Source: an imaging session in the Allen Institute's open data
# A column of visual cortex that breaks into four beats a second while watching films

For about a sixth of this session, a patch of mouse primary visual cortex chopped its response to a film into pulses. Nearly every neuron, from just under the surface to the deepest plane imaged, rose and fell together at 3.8 cycles per second, for about a second at a time. Particular scenes tended to set these bouts off. They almost never occurred while one scattered set of 75 neurons was highly active. During bouts the cells lost about 40% of their responses to their best scenes, yet a handful of cells at the very top of the cortex became more active than before.

Rhythms of 3–5 Hz in mouse visual cortex are known from electrodes and voltage imaging. This recording shows one cell by cell, in 2,832 neurons across several layers.

## The circuit and the experiment

Primary visual cortex receives signals from the eye through the thalamus, mainly in layer 4. Layer 4 drives layers 2 and 3 above it, and layer 5 below carries much of the output. Layer 1, at the surface, holds the dendritic tips of deeper cells and a sparse population of inhibitory neurons.

The mouse, a four-month-old male, carried a fast calcium sensor (jGCaMP8s) in both excitatory and inhibitory neurons, tethered to ribosomes to concentrate it in cell bodies. Eight planes, each 400 µm square, were imaged about 11 times a second at depths from 45 to 320 µm. The top plane was sparse, as expected at the border of layer 1. Cell bodies were smallest and most crowded at 240–280 µm and larger again at 320 µm. This suggests that the column reached through layer 4 to the top of layer 5, though no stain confirms it.

The session involved no task. For 76 minutes the head-fixed mouse watched 55 films once each and, midway, one 81-second film 20 times in a row. Whether it had seen them on earlier days is unknown. The film frames, running speed and pupil size were not available. Cell types and arousal are inferences throughout.

## The film invites the rhythm, and the brain mostly keeps the time

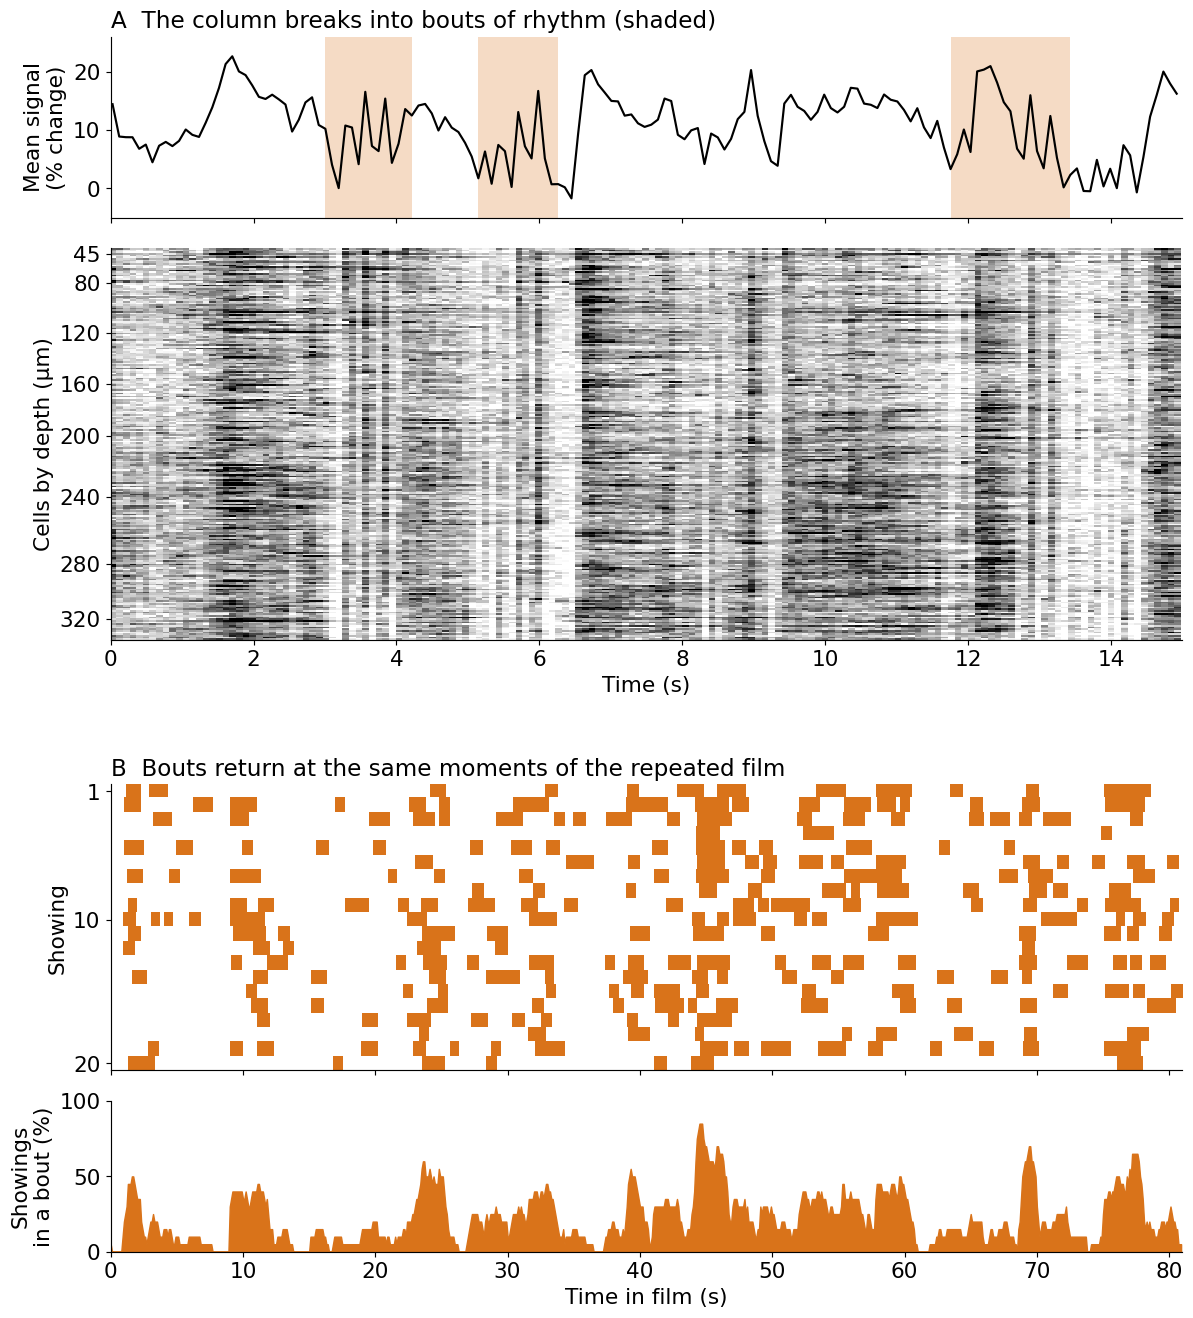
*A: fifteen seconds of activity, averaged over all cells and shown by depth, with darker meaning more active. B: bouts during the 20 showings of the repeated film.*

**Almost the whole column joins in.** The cells produced 597 bouts, counting those that lasted at least 0.7 seconds. The typical bout lasted 1.2 seconds, or about four beats, and the longest lasted 5.4 seconds. Bouts filled 18% of the session, or between 7% and 25% under stricter or looser definitions. The frequency hardly varied: the middle half of bouts ran at 3.6–4.0 Hz. More than 99% of neurons followed the rhythm, all within the same half of the cycle. This does not mean that each fired on every beat.

Breathing can shake the brain at a similar rate, and light from neighbours can make a silent cell seem active. Neither fits well. Movement should brighten some cells and dim others, whereas these brightened together. In absolute light, the beat was 1.9 times larger in a typical cell body than in the tissue around it, and 94% of cells still followed it with that surrounding signal wholly removed. The beat also depended on the film and reached different depths at different times.

**Particular scenes trigger bouts.** About 45 seconds into the repeated film, the column was in a bout on 17 of 20 showings, against an average of 22% across the film. Other moments never held one. The odd and even showings agreed on where bouts fell, with a correlation of 0.62. None of 1,000 time-shifted comparisons exceeded 0.32.

One trigger seems to be a loss of drive. In the fifth of moments when activity fell most steeply on bout-free showings, bouts began at a rate of 20 per minute. Elsewhere they began at 9–12 per minute, so these falls accounted for about a third of bouts. Weak drive alone was not enough, since the least exciting parts of the film started only 9 per minute.

The film only partly set the timing of individual beats. When two showings held a bout at the same moment, about 30% of the rhythm's power repeated in step with the film. At the 45-second scene the share reached 58%, so the picture itself may pace those beats. Overall, the rhythm is mostly not a copy of flicker on the screen.

A probable mechanism is rebound. When excitation is withdrawn, inhibition briefly wins, and thalamic cells released from it fire a burst that starts the next cycle. Other work ties this rhythm to the loop between thalamus and cortex (Nestvogel and McCormick, 2022), although its origin is debated and the thalamus was not recorded here.

Stimuli made familiar over four days are known to evoke similar oscillations (Gao and colleagues, 2021), but half an hour of repetition did not build this one. Bouts filled 25% of the first showing and, if anything, became rarer over the next nineteen. They were also common during films shown only once, filling 15% of that time.

## Each beat passes through the layers, and visual responses weaken

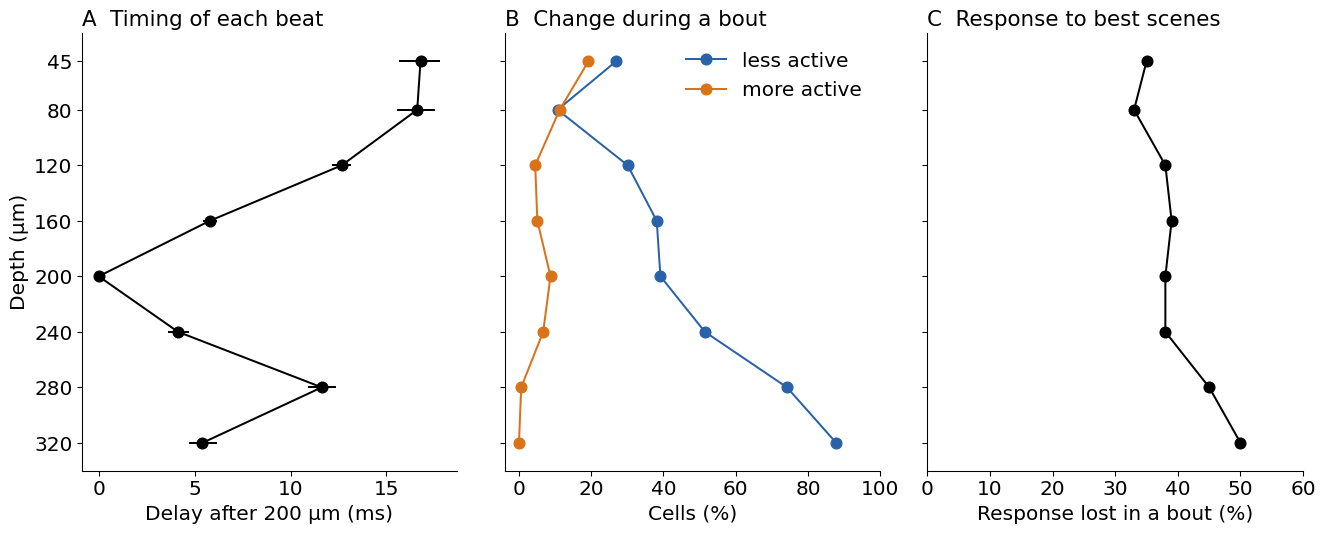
*A: delay of the beat at each depth, with 95% intervals. B: cells reliably less or more active in bouts than just before them. C: response lost when a bout coincides with a cell's best scenes.*

**The beat appears first in the middle of the column.** Cells at 200 µm led. Those at 160 µm followed after 6 ms, those at 120 µm after 13 ms, and those in the top two planes after 17 ms. Downwards the order was less simple, with delays of 4 ms at 240 µm, 12 ms at 280 µm and 5 ms at 320 µm.

These delays are shorter than one image frame and are averages over hundreds of cells and bouts. They hold between planes that were scanned at the same instant: cells at 200 µm led those at 160 µm in 88% of bouts, and cells at 240 µm led those at 120 µm in 89%. Differences in how fast the calcium signal decays would explain only about 2 ms, though its rise was not measured.

The upward sequence resembles input from the thalamus spreading into layers 2 and 3, and the second early point, at 320 µm, could reflect direct thalamic input to layer 5. The fit is imperfect: the leading plane lies just above the presumed layer 4, and cells at 280 µm, within that layer, were late. Fast responses to the film itself reached the depths in nearly the same order. The rhythm therefore seems to travel the ordinary route of visual signals, and the order alone does not reveal where it is generated.

**Responses shrink during bouts, most of all in deep cells.** When a bout coincided with a neuron's best scenes, its fluorescence rose on average 30% above baseline. At the same film moments without a bout it rose 50%. Nine cells in ten lost some of their response. Even at the crest of each beat, fluorescence responses reached only about two thirds of normal. The small signal during a cell's least effective scenes was almost unchanged, so bouts mainly removed the peaks.

The loss was 33% at 80 µm, about 38% from 120 to 240 µm, and 50% at 320 µm. Overall activity showed a steeper gradient below the top plane. At 80 µm, 11% of cells reliably fell during bouts and as many rose. At 320 µm, 88% fell and practically none rose.

Much of the picture survived. A single tenth-of-a-second snapshot of the population identified the moment in the film to within half a second 77% of the time during bouts. It did so 89% of the time at the same moments outside bouts, where chance is about 1%.

Recordings from inside neurons have also found that this rhythm reduces responsiveness (Einstein and colleagues, 2017). The likely reason is that each cycle includes a pause in excitation, which cuts short the sustained firing that a good scene would cause. If the deepest plane is layer 5, the column's output suffers most. The reverse reading remains possible, in which a moment of weak drive tips the cells into a bout, although responses were still normal in the second before one.

## Seventy-five cells mark when the rhythm rarely starts

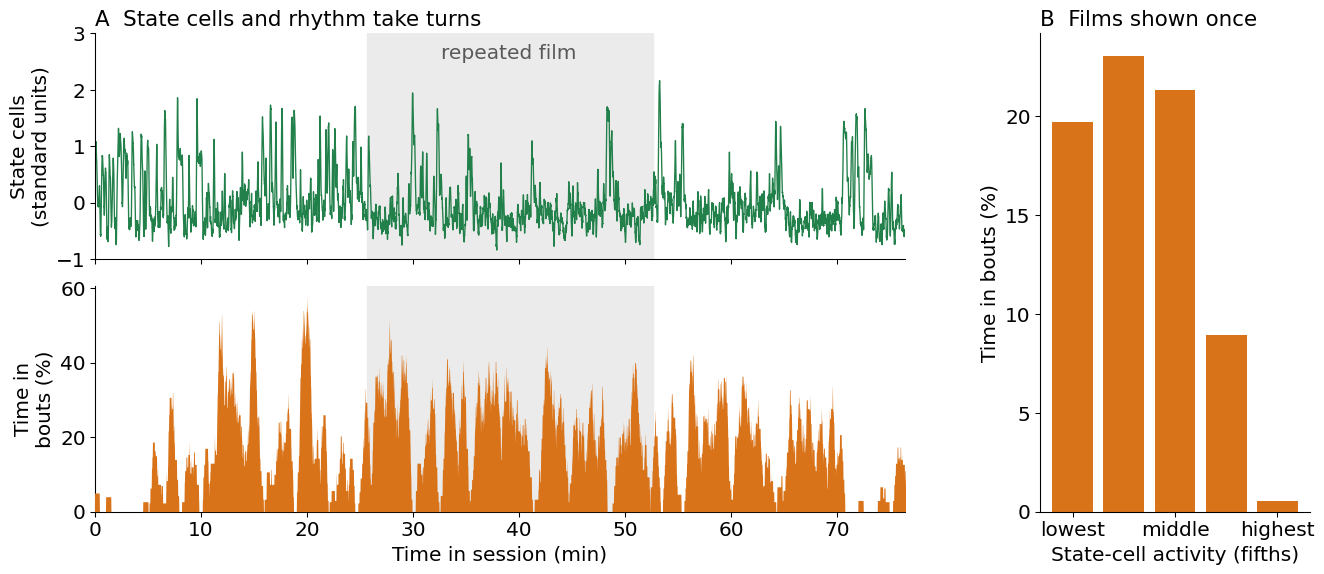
*A: activity of the state cells, and time spent in bouts by the rest of the column. B: bouts almost vanish when the state cells are most active. A standard unit is one standard deviation of a cell's own signal.*

Most pairs of neurons here were nearly independent, with a typical correlation of 0.05. A few small groups stood out because their members varied together from one showing of the repeated film to the next. The four largest held 5% of all cells. They stayed coherent during the other 55 films, with average correlations of 0.35–0.44, and members more than 150 µm apart were about as alike as the rest.

**The largest group signals a state that all but excludes the rhythm.** These 75 "state cells" lay at every depth, 22 of them in the deepest plane. They switched on together in 48 episodes of five seconds or more, which typically lasted 12 seconds. During the single-showing films, bouts filled 21% of the time when these cells were at low or middling activity, and 0.5% when they were in their top fifth. High activity in the rest of the column was a much weaker sign, leaving bouts at 8%.

The state cells fell sharply during bouts, which adds to this contrast, but they also gave advance notice. After four bout-free seconds, the chance of a bout in the next two was 3% if they had been highly active, and 20–30% if they had been quiet.

These episodes are probably arousal or movement. Fluctuations shared by cells at the image border, which are sensitive to brain motion, were 1.7 times larger during them, and the rest of the column was about 20% more active at matched film moments. Inhibitory neurons of the VIP and Lamp5 classes are known to be more active during running than during synchronised rest (Bugeon and colleagues, 2022). The group may mix such cells with deep excitatory neurons. They need not block the rhythm themselves, since one arousal signal could both excite them and stop the thalamus from bursting. Einstein and colleagues, however, found the rhythm at both high and low arousal.

Two results here also complicate this reading. In the first five minutes, bouts filled only 1% of the time even when the state cells were quiet, so something slower also held the rhythm back. The active state also did not make the film easier to read. The moment in the film was identified four to seven percentage points less often, perhaps because the eyes moved or because this state was rare among the showings used for comparison.

## The cells that go the other way

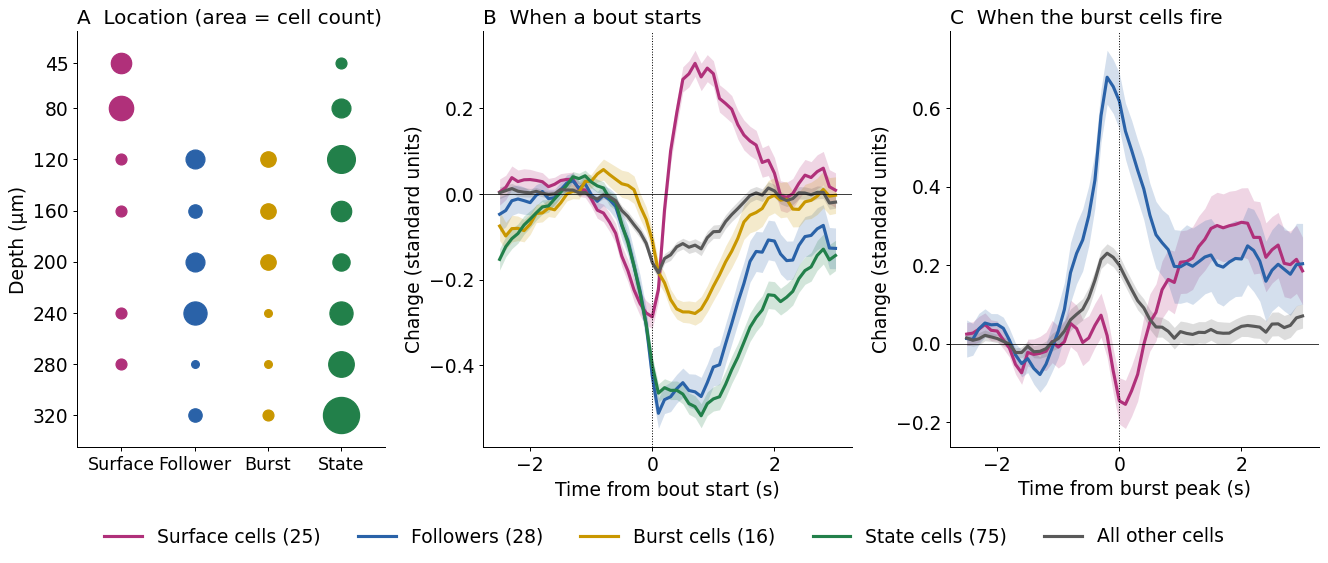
*A: depths of the four groups. B: their activity around 236 isolated bouts. C: activity around 89 discharges of the burst cells. B and C come from the films shown once; shading is the standard error.*

**A surface group gains activity while the column loses it.** Of these 25 cells, 17 lay in the top two planes. Their beat was 6.5 times that of the surrounding tissue, the strongest of the four groups. They dipped with all the others as a bout began, then climbed above their starting level within about half a second. The group rose in 73% of bouts, whereas the bulk of the column rose in 19%. It was not uniform: 17 members reliably rose and five reliably fell.

The most extreme individual cells point to the same place. Of the 11 neurons most consistently excited by bouts, eight lay at 45 µm, a plane holding under 3% of all cells. Those eight followed the film poorly, with about half the usual consistency between showings. Their position suggests layer 1 inhibitory neurons. If so, the tips of deeper cells' dendrites receive extra inhibition during a bout, which might help explain why deep cells lose the most. That link is a guess. The surface group was even more active in the arousal-like episodes, so it is not dedicated to the rhythm.

**Two deeper groups track the column in different ways.** Twenty-eight "followers", all at 120 µm or below, mirrored the summed activity of the other cells with a correlation of 0.87. Random sets of that size reached 0.78, but single followers stood out more clearly, at 0.57 against 0.22 for a typical cell. They were 1.7 times brighter than their neighbours and responded broadly, staying above half their peak for 15 seconds of the repeated film, against 2 seconds for a typical cell. All 28 fell during bouts. Parvalbumin inhibitory neurons, which pool input from many nearby cells, would respond this broadly, although Bugeon and colleagues found that class more active, on average, during synchronised rest.

Sixteen "burst cells", also at 120 µm or below, discharged together about twice a minute for about a second. They barely followed the rhythm, with a beat no larger than that of the surrounding tissue. When they fired, the column as a whole was excited, yet the surface group dipped, before rising above its starting level a second later. From second to second, random sets of cells at the surface group's depths correlated with the burst cells at +0.24. The surface group itself correlated at −0.04, or −0.36 once the activity common to the whole column was allowed for. This opposition held outside bouts too.

A known circuit has this shape. In auditory cortex, somatostatin neurons strongly inhibit a class of layer 1 neurons and control their sensory responses (Abs and colleagues, 2018). If the burst cells are somatostatin neurons, their decline during bouts would release the surface cells just as each beat excites them. Marker genes could test this; correlations cannot establish it.

## Beneath the rhythm, almost no cell ignores the film

**The film code is nearly universal, brief and slowly changing.** All but one of the 2,832 neurons repeated their response to the film better than chance. The median correlation between two showings was 0.25, rising unevenly from 0.16 in the top plane to 0.32 in the deepest. Only 22 cells fell below 0.05, and 14 of those were in the top two planes. Removing all surrounding light barely changed these correlations, and no cell appeared to be counted in two planes. Very dim or silent neurons may have gone undetected. Among those seen, the column was sparse in time: nearly every cell had something to respond to, but strongly so for only about 2 seconds out of 81.

Boundaries between films had modest effects. A new film raised the mean signal from 9% to 12% above baseline in its first half second, but activity rose at only 31 of 54 changes, and bouts became no more common. When the last film ended, activity fell at every depth, and no distinct population took over in the seven seconds that remained.

The pattern across cells changed gradually. Neighbouring showings correlated at 0.36, and showings 20 minutes or more apart at 0.28. The focus slipped by about 11 µm over the session, but cells with the steadiest brightness changed just as much as the least steady.

One exception warns against calling this learning. The two most similar showings, at 0.55, were the sixth and the eighteenth, 16 minutes apart. They were also the only two that directly followed a strong episode of state-cell activity. A plausible guess is that each episode left the eyes in the same new position, so that the same part of the film fell on the same cells. One pair of showings can only hint at this, but the response to a scene may depend on what the animal was doing just before, as well as on the scene.

